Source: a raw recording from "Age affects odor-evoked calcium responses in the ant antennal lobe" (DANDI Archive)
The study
The authors image calcium in the antennal lobe of living clonal raider ants (Ooceraea biroi) during odour stimulation, and ask whether odour coding differs between young, nurse-like ants (about two weeks old) and older, forager-like ants (about two months old). Five general odorants, two alarm pheromones (3% or 48%) and paraffin oil solvent were used.

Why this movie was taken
It is one of many recordings, not chosen for what it shows. A 61-day-old worker was given 3% ethylpyrazine, a general odorant, triggered from 2.4 to 7.4 s. GCaMP6s in Orco-positive olfactory sensory neurons reports calcium in their axons in the glomeruli (two-photon). Right antennal lobe; up is lateral, right anterior, though the picture may be rotated or mirrored. Top row: mean of 4 planes 25-70 µm deep; bottom: 4 planes 85-130 µm deep; other glomeruli are missed. Left: fluorescence. Right: dF/F against the first 3 volumes (dark grey none, brighter a rise, black a fall). 40 volumes, 1.21 s apart, 0-47.18 s; 0.385 µm pixels. Planes were aligned in x and y only: depth shifts can cause flicker or mottling, and bleaching slow dimming.

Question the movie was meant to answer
Does fluorescence in the antennal lobe change around the odour stimulus, and if so where, when and for how long?

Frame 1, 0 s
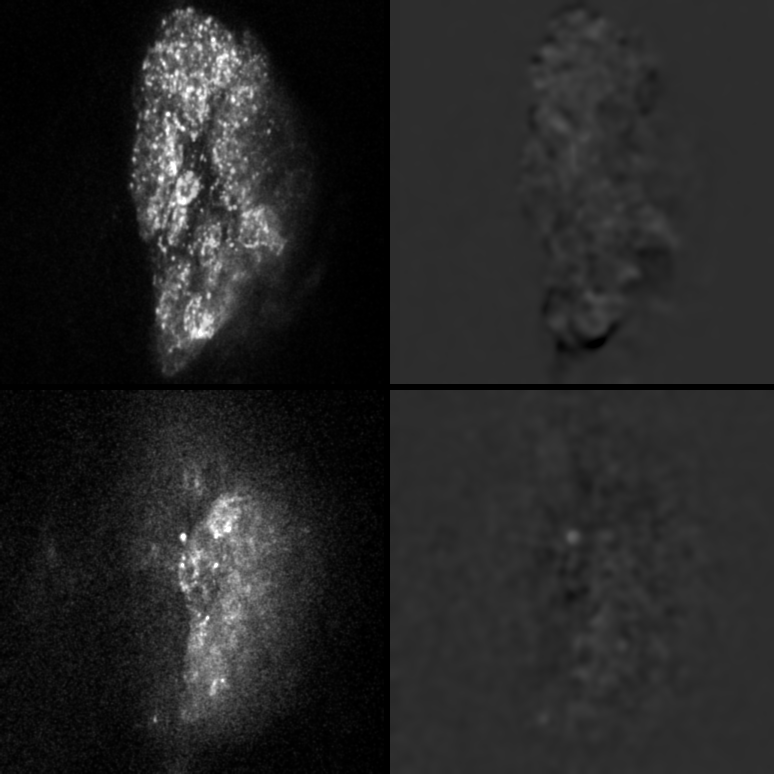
The antennal lobe is the ant's first olfactory relay, and here it is resting before the odour arrives. Olfactory sensory neurons in the antenna carry receptors that work with the co-receptor Orco. Odour binding opens these channels, spikes travel down the axons, and calcium enters the terminals, where it drives transmitter release onto projection and local neurons. In insects generally, axons sharing a receptor converge on the same glomerulus, so an odour is read out as a set of active glomeruli. Ants have hundreds, and ethylpyrazine will test which of those sampled here respond in an older, forager-like worker.

GCaMP6s already outlines the axons through resting calcium and indicator level: the shallow planes show densely packed, speckled terminals, some forming rim-like glomerular outlines around dimmer cores, while the deep planes show fewer, blurrier ones, probably because tissue scatters light. Brightness here reflects axon density and expression as well as activity.

No glomerulus stands out as active. The dF/F is close to zero, as expected for a volume that belongs to its own baseline. The dark crescent at the probable medial end of the shallow lobe follows an edge, suggesting slight tissue movement, and the small bright deep spot is punctum-sized, not glomerulus-sized.

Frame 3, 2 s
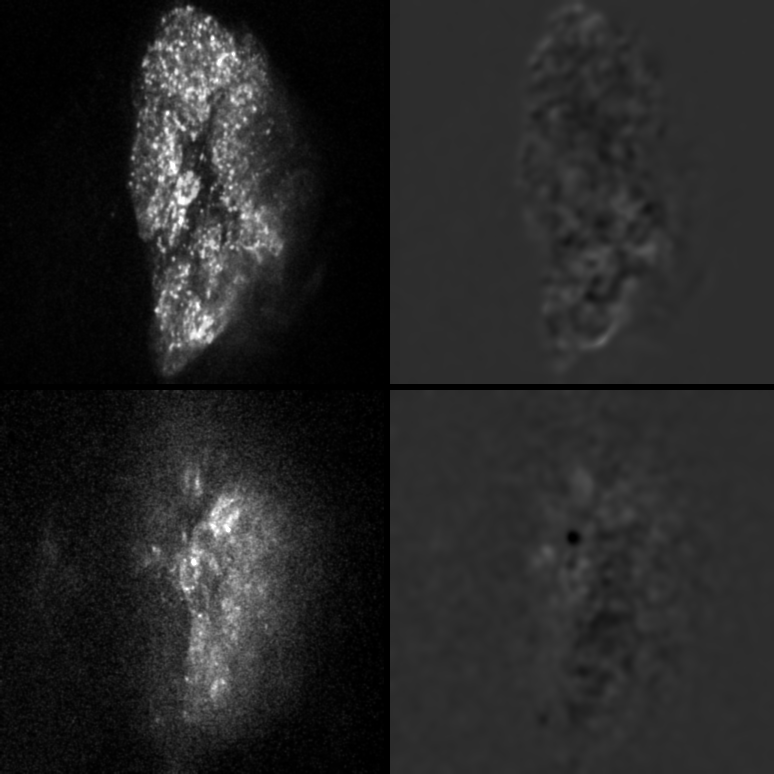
The sensory axons are still at rest: no glomerulus has filled with calcium in either depth range, although this volume falls at about the moment the odour is triggered. That is no sign of insensitivity, since vapour must still reach the antenna, open Orco-containing channels and send spikes to the terminals before GCaMP6s, itself a slow reporter, brightens.

What changes is the position of the tissue. The crescent at the probable medial end of the shallow lobe goes from dark to bright along the same edge, and the bright deep punctum disappears, leaving a dark spot, while neighbouring terminals come into view. The lobe has probably shifted in depth, perhaps through haemolymph pulsation or muscle movement; a calcium fall in one punctum is less likely. Because these three volumes form the baseline, their deviations must also roughly cancel, so part of the sign reversal is arithmetic. This mottling is the noise that a real response must exceed, by filling whole glomeruli and persisting over several volumes.

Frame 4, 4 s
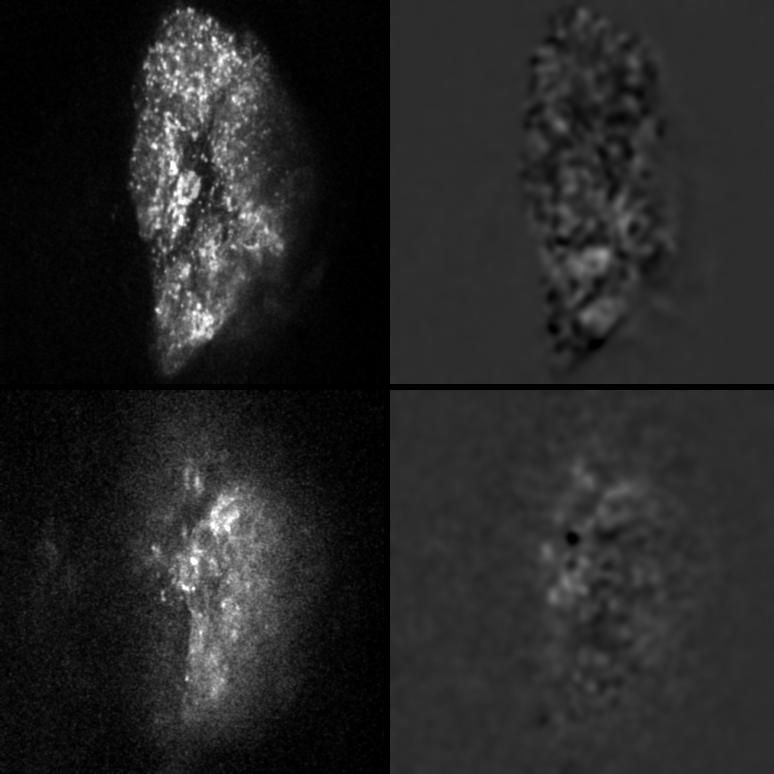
The sensory axons show no convincing answer to the odour yet, about 1.2 s after the trigger. Two glomerulus-sized patches in the medial half of the shallow lobe rise above baseline, one near the medial tip and a stronger one, up by roughly 35%, just lateral to it. A response would mean that ethylpyrazine had opened Orco-containing channels on the neurons feeding those glomeruli, and that calcium was filling terminals whose neighbours stayed as they were.

The neighbours do not stay as they were. The whole shallow lobe becomes mottled with rises and falls, the medial edge darkens beside one patch, and the fine arrangement of medial terminals departs clearly from that of the baseline volumes. The lobe has therefore probably shifted in depth, bringing different axons into focus. In a second ethylpyrazine trial of this ant, these patches do not rise at this time, which also argues against an odour response. The weaker, patchy rises in the deep planes are no more decisive. The dark deep spot probably persists because the bright punctum in the first volume inflated its baseline, rather than through ongoing calcium loss.

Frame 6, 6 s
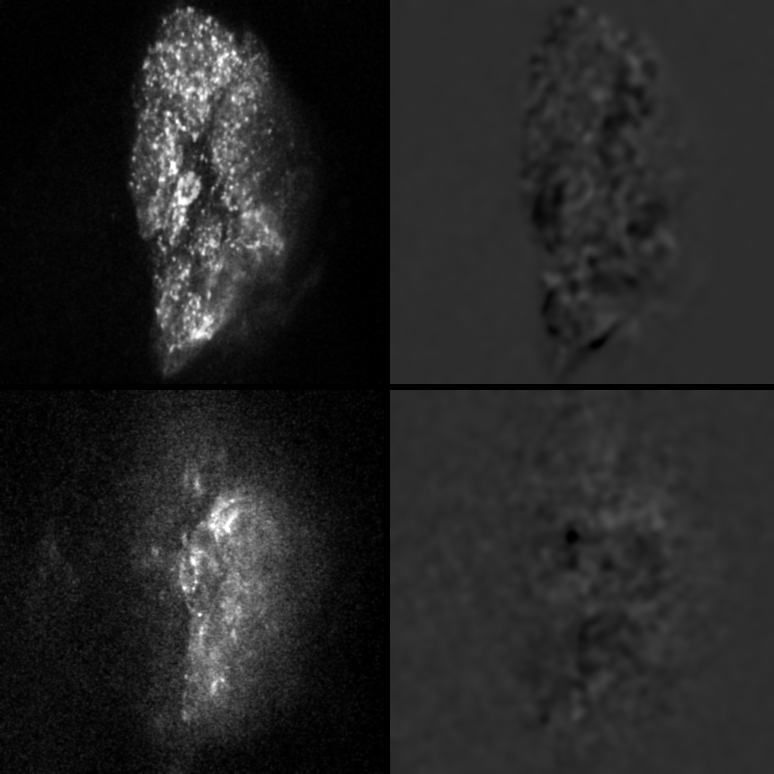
The sensory axons show no sustained glomerular response, even though the odour trigger is still on. The stronger of the two medial shallow patches that rose at 4 s halves within one volume and is back near baseline now, and the other has gone. GCaMP6s clears slowly, so firing would have had to stop almost as soon as it began. Tissue movement is the simpler reading: as the patches fade, the lobe-wide mottling eases and the fine arrangement of medial terminals returns towards that of the baseline.

The silence does not show that these receptors ignore ethylpyrazine, since the trigger opens the odour line and vapour may take some time to reach the antenna. The new dark patches in the shallow lobe and the dark line along its medial edge probably mark axons leaving focus, though inhibition of resting firing cannot be excluded. In the deep planes, a faint, diffuse rise in the lateral part has lasted across three volumes, but it is too weak to call a response.

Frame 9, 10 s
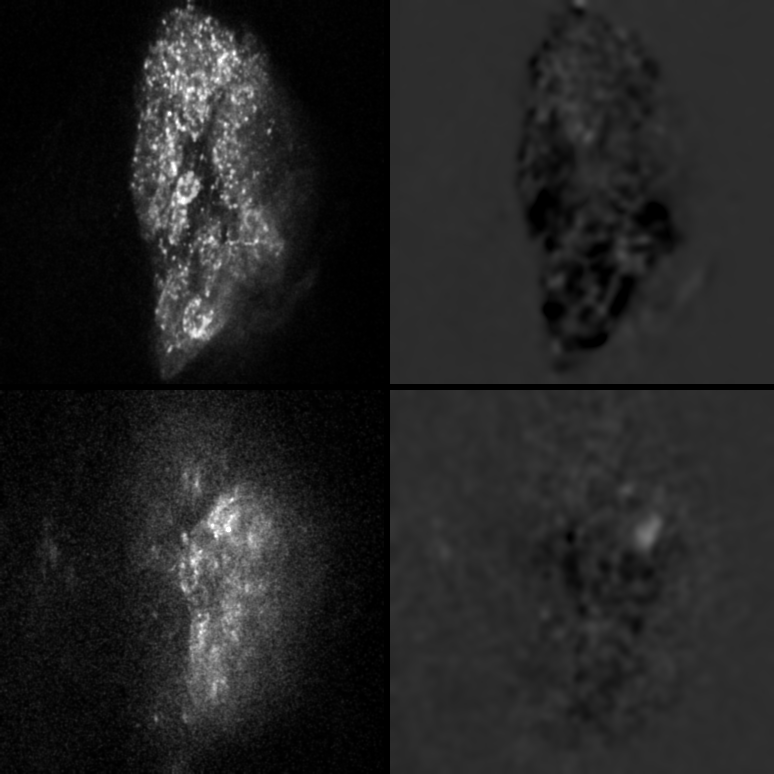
The sensory axons of one deep glomerulus now fill with calcium, and this is most likely the lobe's answer to ethylpyrazine. At the lateral, probably anterior side of the deep planes, a compact patch about 13 by 7 µm brightens by some 14% at 8 s and 39% by 10 s, having been at baseline through 7 s. The surrounding deep terminals keep their fine arrangement, so a new focal plane is a poor explanation.

The onset comes about 6 s after the trigger, just after it ended. The same glomerulus rises with the same delay in a second ethylpyrazine trial of this ant, as does one in a similar place in another 61-day-old ant, but it does not rise when this ant is given 4-methyl-3-heptanol. A matching delay across trials suggests slow vapour delivery to the antenna, though slow receptor recruitment is also possible.

The shallow axons meanwhile darken through the medial half, most sharply along its edges, and a bright cluster near the medial tip becomes a ring of terminals around a dimmer core. Small movements in depth probably explain this, but bleaching or reduced resting firing may add to it.

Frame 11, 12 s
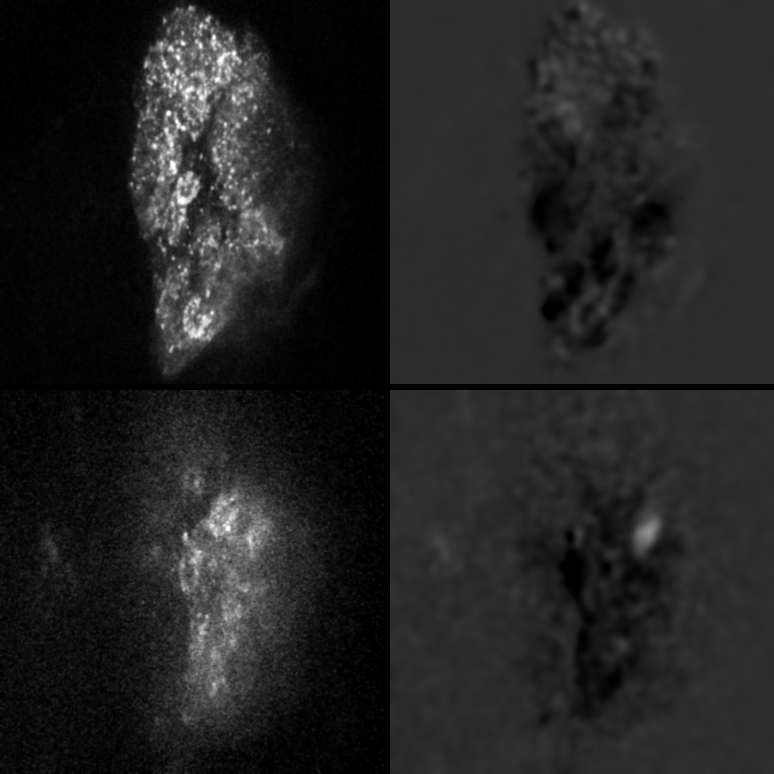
The sensory axons of the same deep glomerulus hold raised calcium, now almost 5 s after the odour trigger ended. The rise levels off near 50% above baseline by 11 s and stays there, while the terminals become distinct beside the brighter neighbouring cluster. A plateau rather than a peak and fall means that the receptors are still driving their axons, since GCaMP6s would already be dimming after a brief burst. Vapour arriving late and lingering could do this, or the receptor may be slow to close once it has bound ethylpyrazine.

The surrounding deep axons darken instead, by roughly 15%, most sharply along the posterior edge, while a faint structure outside the lobe brightens. Slight displacement, bleaching or reduced resting firing could each contribute, and this movie does not separate them. The neighbouring terminals nevertheless keep much of their arrangement, so the rise confined to one glomerulus is better read as calcium than as a shift into focus.

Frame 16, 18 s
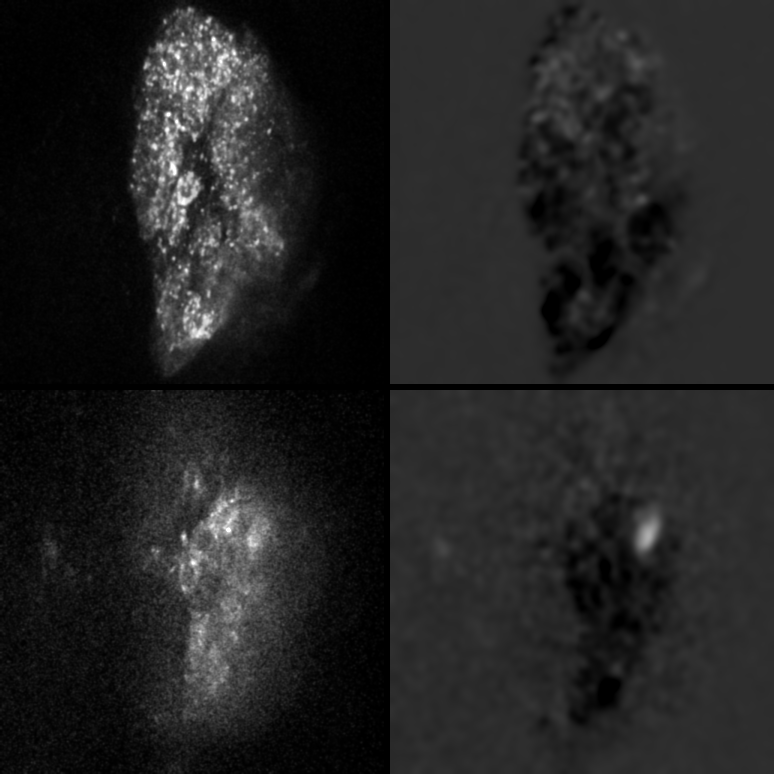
The sensory axons of the one deep glomerulus keep their calcium raised through every volume, climbing slightly from about 50% to some 60-65% above baseline by 16-18 s, more than 10 s after the odour trigger ended. GCaMP6s decays within a few seconds at most, so these axons must still be receiving calcium. Ethylpyrazine lingering in the airflow or on the antenna could keep the receptors open. The receptor may also be slow to shut off: in Drosophila, particular odorants, with a class of pyrazines among the reported cases, leave certain receptors firing long after a brief pulse, while other strong activators end within seconds [PMC4735300]. This movie cannot tell the two apart.

The tissue around them is less steady. In the shallow planes, the dark rim at the medial tip deepens at 16 s, eases at 17 s and returns by 18 s, while in the deep planes the posterior dark streak breaks up and the faint structure outside the lobe fluctuates. The glomerulus does not follow these shifts, which supports a real calcium rise. The widespread darkening is still poor evidence for inhibition.

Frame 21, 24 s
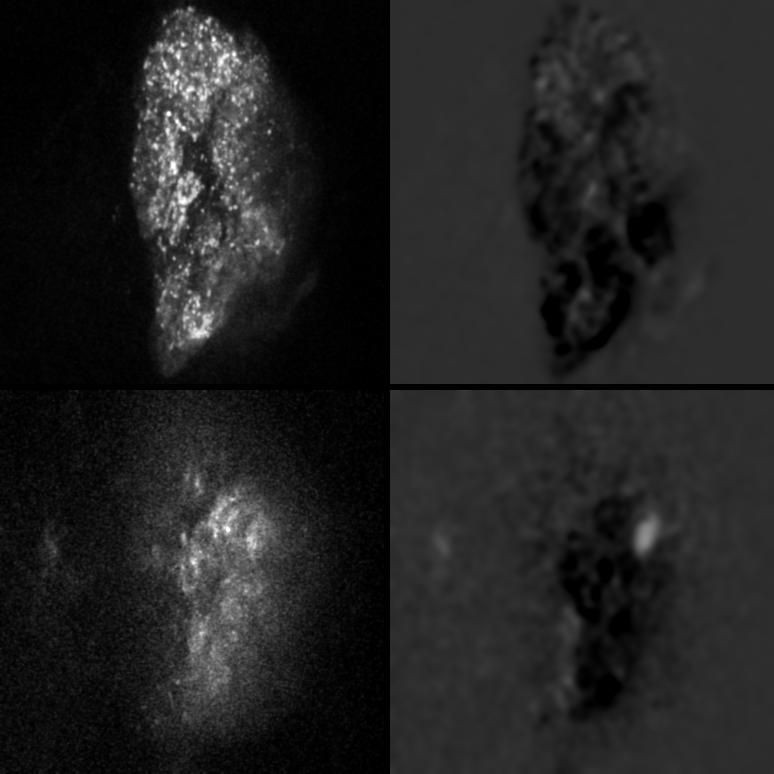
The sensory axons of the deep glomerulus still hold raised calcium almost 17 s after the odour trigger ended. Their signal sits between about 50% and 60% above baseline from 21 to 24 s, slightly below its level at 16-18 s. A gentle decline, as receptors adapt or residual ethylpyrazine clears, would fit, but the volume-to-volume scatter is about as large as the drop. A fall this small is certainly not GCaMP6s clearing after firing stops.

The tissue around it is still unsettled. The surrounding deep axons darken further, most clearly at 23 s, and a faint bright strip appears along the posterior edge at 24 s. In the shallow lobe, the anterior corner darkens, the central ringed glomerulus loses its clear rim, and a faint process outside the lobe reappears. Axons sliding slightly through focus explain this mixture better than inhibition, though bleaching may add to the losses. No second glomerulus convincingly joins the first, so the response in these planes stays confined to one, as expected if ethylpyrazine drives few of the receptor types sampled.

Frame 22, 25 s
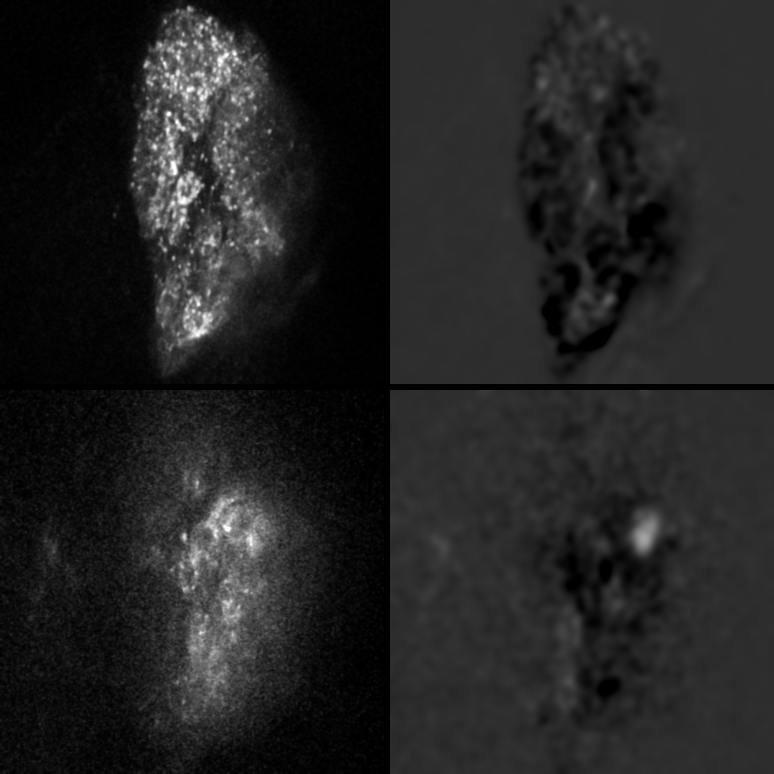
The sensory axons of the deep glomerulus still hold their raised calcium nearly 18 s after the odour trigger ended. Its signal, close to 60% above baseline, is at least as strong as at 24 s, so no steady waning has set in.

The deep axons around it recover part of their lost fluorescence within a single volume, the posterior and medial ones going from about 20% below baseline to 12% below, and a cluster of terminals near the middle of the deep lobe becomes distinct. Bleaching cannot reverse like this. The shallow medial axons brighten only a little, and their fine arrangement is still almost that of the preceding volumes, so the shallow lobe has not moved far, although a dark crescent sharpens along its medial edge. Slight movement at depth, or a small rise in firing across these axons, could produce the recovery, and one volume cannot separate them.

The bright glomerulus broadens slightly, probably because a slightly different section of it is sampled. That it stays bright while its neighbours change supports raised calcium.

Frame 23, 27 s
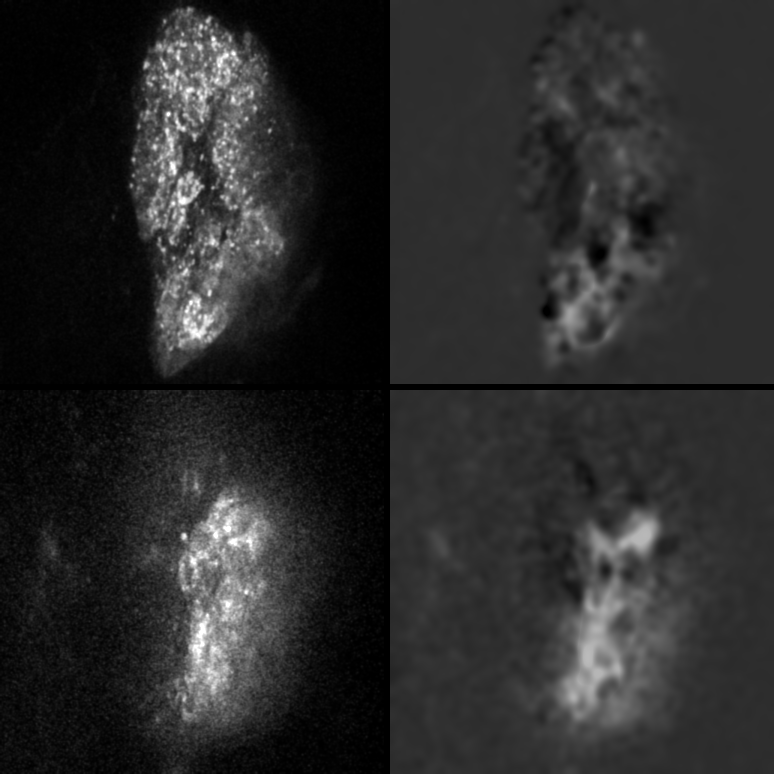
The sensory axons across the medial part of the lobe brighten abruptly at both depths. Within one volume, the deep posterior band goes from about 12% below baseline to over 50% above it, and the shallow medial axons from about 14% below to 18% above, while the lateral shallow lobe changes much less. Broad odour-driven firing is unlikely to begin some 19 s after the trigger ended. Both a movement and a shared spontaneous rise in calcium could be this fast.

The tissue does move: the fine arrangement of terminals changes between these two volumes more than in the preceding ones, new bright strands appear along the posterior side of the deep lobe, and the shallow medial edge flips from a dark crescent to a bright rim. Yet a depth shift alone should leave a mixture of gains and losses, and here the deep medial axons gain almost everywhere. A burst of shared firing accompanied by movement, as when the ant itself moves, would fit, but this is a guess. If calcium is involved, the brightness should fade while the new arrangement stays.

The persistent deep glomerulus joins the rise, reaching nearly 80% above baseline, and merges with a neighbouring band.

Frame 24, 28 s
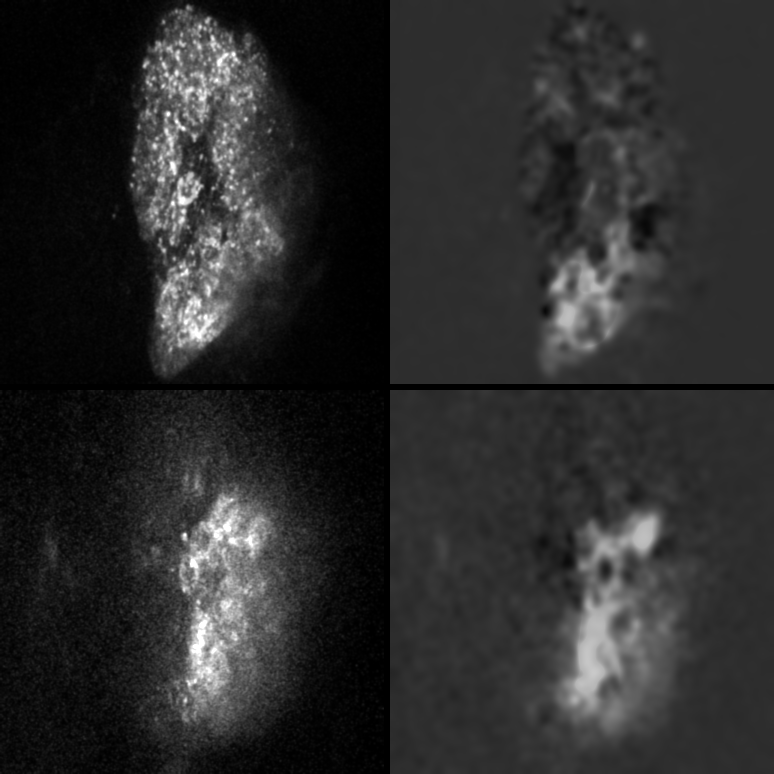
The sensory axons of the medial lobe brighten further at both depths, so the change at 27 s was not a single jump but a rise that builds over successive volumes. The shallow medial axons climb from 18% to about 40% above baseline and the deep posterior band from 54% to nearly 70%. In the shallow planes, terminals fill in around the bright cluster near the medial tip, blurring its outline, and the dark spot just lateral to it shrinks.

The terminals now keep the arrangement they took up at 27 s while they brighten. This favours calcium entering many axons together over continued movement, which would go on changing which terminals are seen. A spontaneous rise shared by many glomeruli could build this way, although some refocusing may still add to it, since the faint process outside the lobe fades. As the lateral shallow lobe barely changes, the activity is regional. More than 20 s after the odour trigger ended, a direct response to ethylpyrazine is unlikely.

The persistent deep glomerulus brightens too, to almost double its baseline, so it carries the shared rise on top of its own.

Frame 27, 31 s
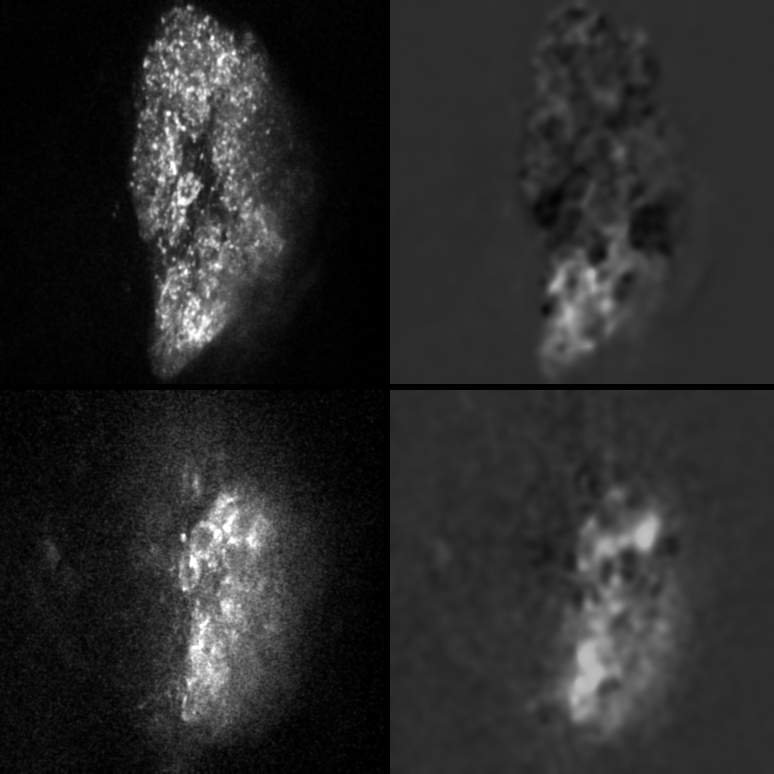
The shared rise in the medial sensory axons peaks around 28-30 s and then partly subsides, unevenly. The shallow medial axons reach about 44% above baseline at 29 s and ease to some 30% by 31 s, while the deep posterior band holds near 65-70% to 30 s and drops to 55% by 31 s, leaving its brightest part near the medial end. In the shallow planes, the bright arc on the anterior side of the medial cluster is lost by 30 s, and the darker areas lateral to it deepen by 31 s.

A calcium transient could decay like this, and glomeruli could differ in how long they fire. The terminals keep the arrangement they took up at 27 s as they dim, which favours fading calcium over tissue sliding back to its earlier depth. The growing shallow dark patches suggest that some refocusing accompanies it.

The persistent deep glomerulus rises with the rest, to a little over double its baseline at 29-30 s, and then eases slightly. It is still close to double at 31 s, about 24 s after the odour trigger ended.

